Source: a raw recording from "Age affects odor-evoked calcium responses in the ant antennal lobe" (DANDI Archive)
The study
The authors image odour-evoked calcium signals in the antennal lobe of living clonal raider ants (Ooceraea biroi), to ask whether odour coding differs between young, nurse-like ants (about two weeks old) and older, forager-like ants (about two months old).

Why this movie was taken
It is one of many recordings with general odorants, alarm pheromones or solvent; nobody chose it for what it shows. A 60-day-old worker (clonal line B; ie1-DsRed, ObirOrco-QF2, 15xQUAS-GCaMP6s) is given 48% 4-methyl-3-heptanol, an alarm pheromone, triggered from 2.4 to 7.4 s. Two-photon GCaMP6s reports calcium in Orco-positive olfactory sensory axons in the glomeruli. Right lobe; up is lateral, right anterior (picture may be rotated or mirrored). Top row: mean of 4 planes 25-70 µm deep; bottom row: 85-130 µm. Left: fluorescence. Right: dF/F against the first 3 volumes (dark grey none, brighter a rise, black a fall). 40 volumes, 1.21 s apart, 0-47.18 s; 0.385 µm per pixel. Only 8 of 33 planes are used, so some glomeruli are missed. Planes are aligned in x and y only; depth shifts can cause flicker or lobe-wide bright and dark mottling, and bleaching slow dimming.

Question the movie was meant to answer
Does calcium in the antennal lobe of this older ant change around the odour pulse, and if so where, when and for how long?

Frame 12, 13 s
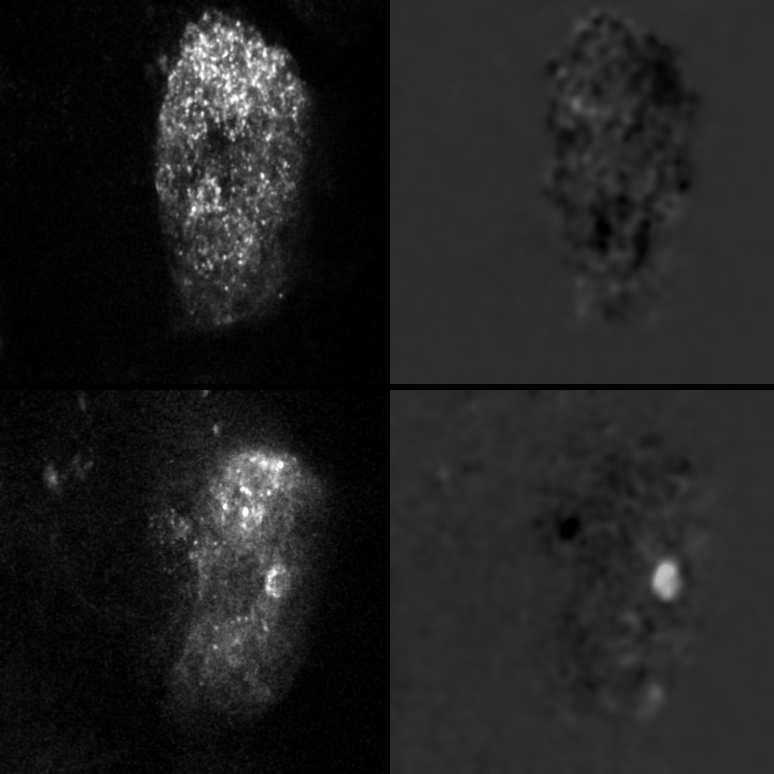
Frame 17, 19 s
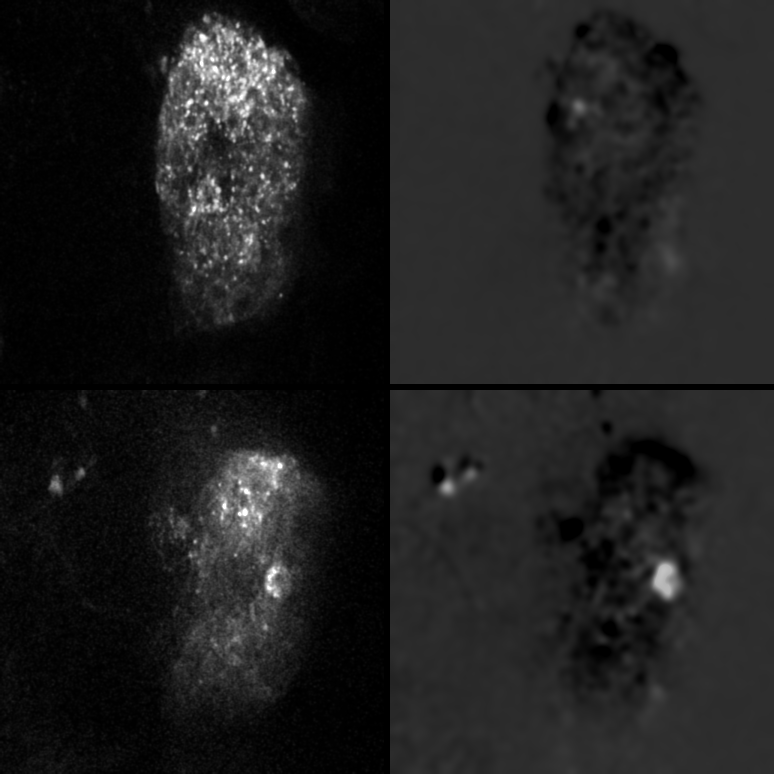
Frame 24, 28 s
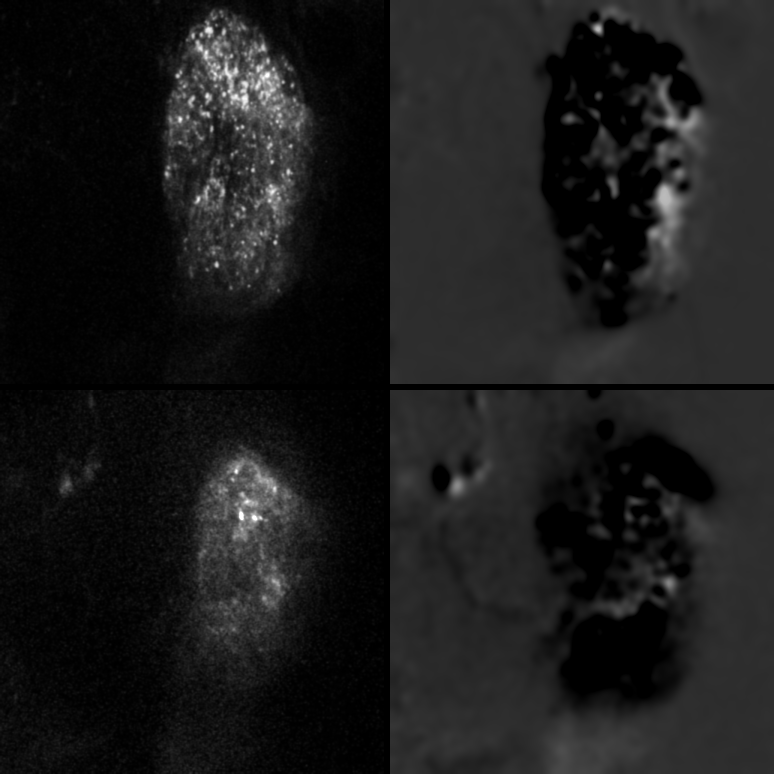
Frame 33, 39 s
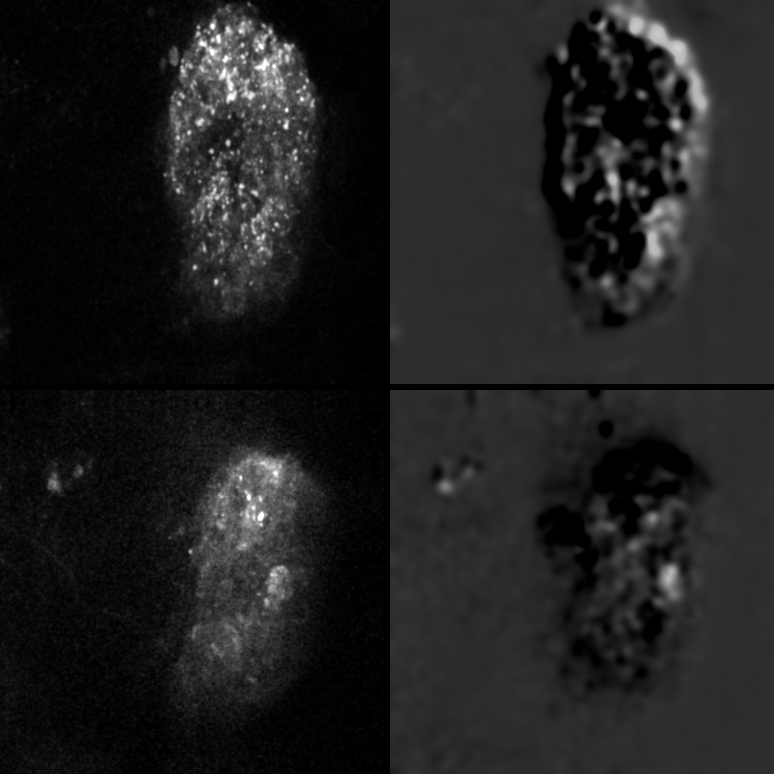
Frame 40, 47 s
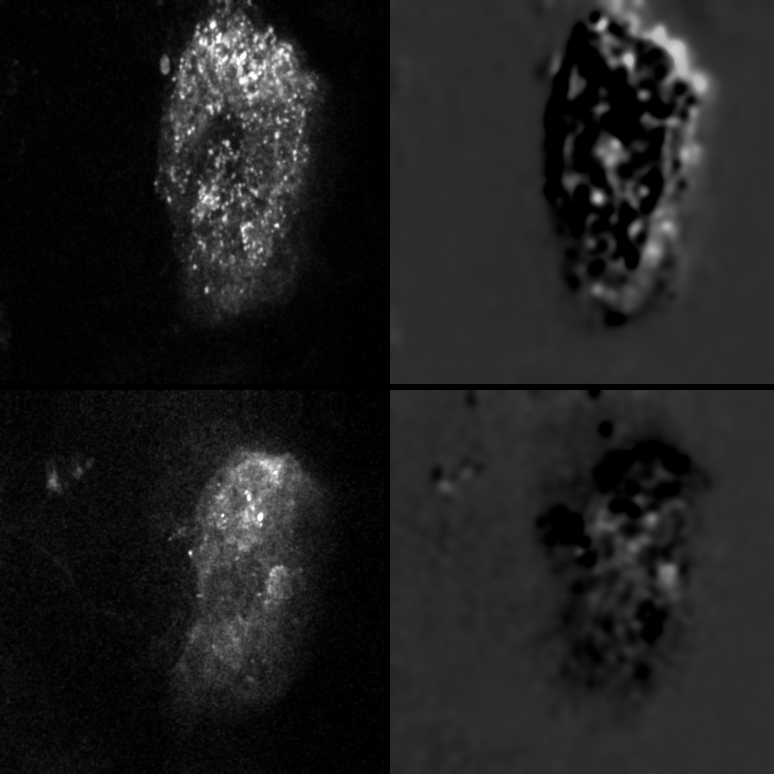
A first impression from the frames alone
One glomerulus keeps loading calcium for almost 20 s after the alarm pheromone valve closes. Seen: the glomerulus appears at about 5-6 s, is up about 80% at 13 s, about 100% at 15-18 s, and is brightest at about 27 s in volumes near the resting position. It is still raised at 36-40 s and weakly at 47 s. Known: GCaMP6s decays within seconds, so decay alone cannot give a continued rise. Inference: odorant lingers in the air or at the receptors, or these sensory neurons fire persistently to the alarm pheromone, which could keep an alarm signal alive after a brief exposure.

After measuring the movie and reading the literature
Ant alarm-smell glomerulus brightens long after the pulse
In 3 of 4 recordings (2 of 3 older raider ants) given a five-second puff of an alarm pheromone, one deep smell-processing unit kept gaining calcium for about 7 to 19 seconds after the valve was due to close, but whether the scent lingered or the nerve cells stayed active was not tested.

What caused this is untested: there was no odour measurement, solvent trial, spike recording, store block or trial order. What is seen is firm. In 3 of 4 recordings, from 2 of 3 older ants, one deep glomerulus given a brief puff of the alarm pheromone 4-methyl-3-heptanol keeps gaining calcium well after the valve was due to close.

In the main movie the signal is up 44% at nominal closure, 92% at 13 s and 132% at 26.6 s, in volumes whose surroundings still match baseline; none of 143 placebo regions rises more than 9% late. It is lower but still raised at 47 s, measured at a shifted depth. The same ant's second trial peaks at about 19 s and a second ant holds a plateau from about 14 to 29 s. By 6-8.5 s the three have reached only 0.37, 0.25 and 0.23 of their late level. A third ant shows nothing clear, either a negative or out of plane. The clips are four-plane averages; that dilutes amplitude and can blend neighbours but would not make a steady local rise.

Is the slowness in the neurons or in the air? The results are split. In both trials of the first ant a superficial spot levels off early, at 0.94 and 1.22 of its late level by 6-8.5 s, so one air stream gave two time courses. But in the second ant another responding spot is slow too, at 0.40, although motion may contribute there. And isopropanol in a young ant also peaks after the nominal closure, at 11-13 s, so the pulse at the antenna is probably late and blurred. Different kinetics between glomeruli are thus supported in one ant, and the 'almost 20 s after closure' is an upper figure.

Ethanol in the same ant evokes no rise, but is not a clean control: the glomerulus starts about twice as bright and drifts down. Carry-over from an earlier alarm trial is possible; order is unknown and the planes match imperfectly.

The nearest paper opened shows that 5 s odours induce a delayed, slow-rising, store-dependent calcium component in Drosophila sensory terminals, with responses of 40-90 s. Another shows receptor-specific firing for minutes after a brief pulse. The source paper probably plots this trace in Figure 3, but the text I read notes slow decline only for 3-hexanone. The parent study could not be opened. What is left as new is an ant and alarm-pheromone example of a known kind.

Verdict: the observation is confirmed and repeats; persistent firing is plausible but unproven, and lingering odour remains a serious rival. A photoionization trace during imaging and the trial order would be the first checks.

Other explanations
1. Odorant lingering or arriving slowly (tubing, vial, cuticle), about 35% as sole cause. For: a 48% less volatile alcohol, no photoionization trace, isopropanol also peaks late, and the second responding spot in the other ant is slow too. Against: two time courses in the same trials in one ant; but adaptation, saturation or inhibition of the faster spot could give that.
2. Calcium release from stores in axon terminals, about 15% as main cause. For: in Drosophila, 5 s odours induce a delayed slow-rising component with total responses of 40-90 s. Not tested here.
3. Depth motion, display averaging or focus, under 3% for the rise and its repeats; larger for the exact decay. Against: texture-matched volumes, flat surround, placebo ROIs, repeats.
4. Indicator decay alone, under 2%: cannot give a continued rise (established knowledge).

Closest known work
Nearest opened: PMC3226658, Drosophila sensory axon terminals; a 5 s odour gives a delayed slow-rising store-dependent calcium component, total response 40-90 s. Same compartment and pulse length; differs in species, reporter and odours. What is left as new is only an example in an ant, for an alarm pheromone, at single-glomerulus resolution.
PMC4735300 (opened): Or42b neurons fire for minutes after 0.5 s of some odorants while other receptors for the same odorant do not; spikes, no continued rise, no pheromone.
PMC5960692 (opened): prolonged post-odour calcium in fly sensory axons with measured odour pulses.
PMC11265976 (opened): same data; amplitude by age, traces probably plotted.
PMC10334690 (not in the open collection): parent study with the same alarm glomeruli; unread and could already show these kinetics.
PMC9941220 (abstract only): alarm pheromone and behaviour of this ant.

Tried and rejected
Depth artefact for the rise: rejected. Saturation: minor and biased against the claim. Repeated frames: none. Dim ventral spot at (265,305) as a fast comparator: dropped; edge placebos reached 0.73 at frame 10 and it is absent in 16046572. Ethanol as a clean negative control: not accepted, starts elevated. Glomerulus-specific kinetics in the second ant: not supported. 16040830: no clear match. Identity as PGa or PGb: not assignable. Projection: each panel is a mean of 4 planes 15 um apart, shown at 8 bits; averaging dilutes the amplitude with non-responding tissue and can mix neighbours, but does not by itself make a steady late rise with a flat surround. Raw planes and 3D registration were not available. The movie was not chosen for this effect by its makers, but the first reader picked this glomerulus from it.

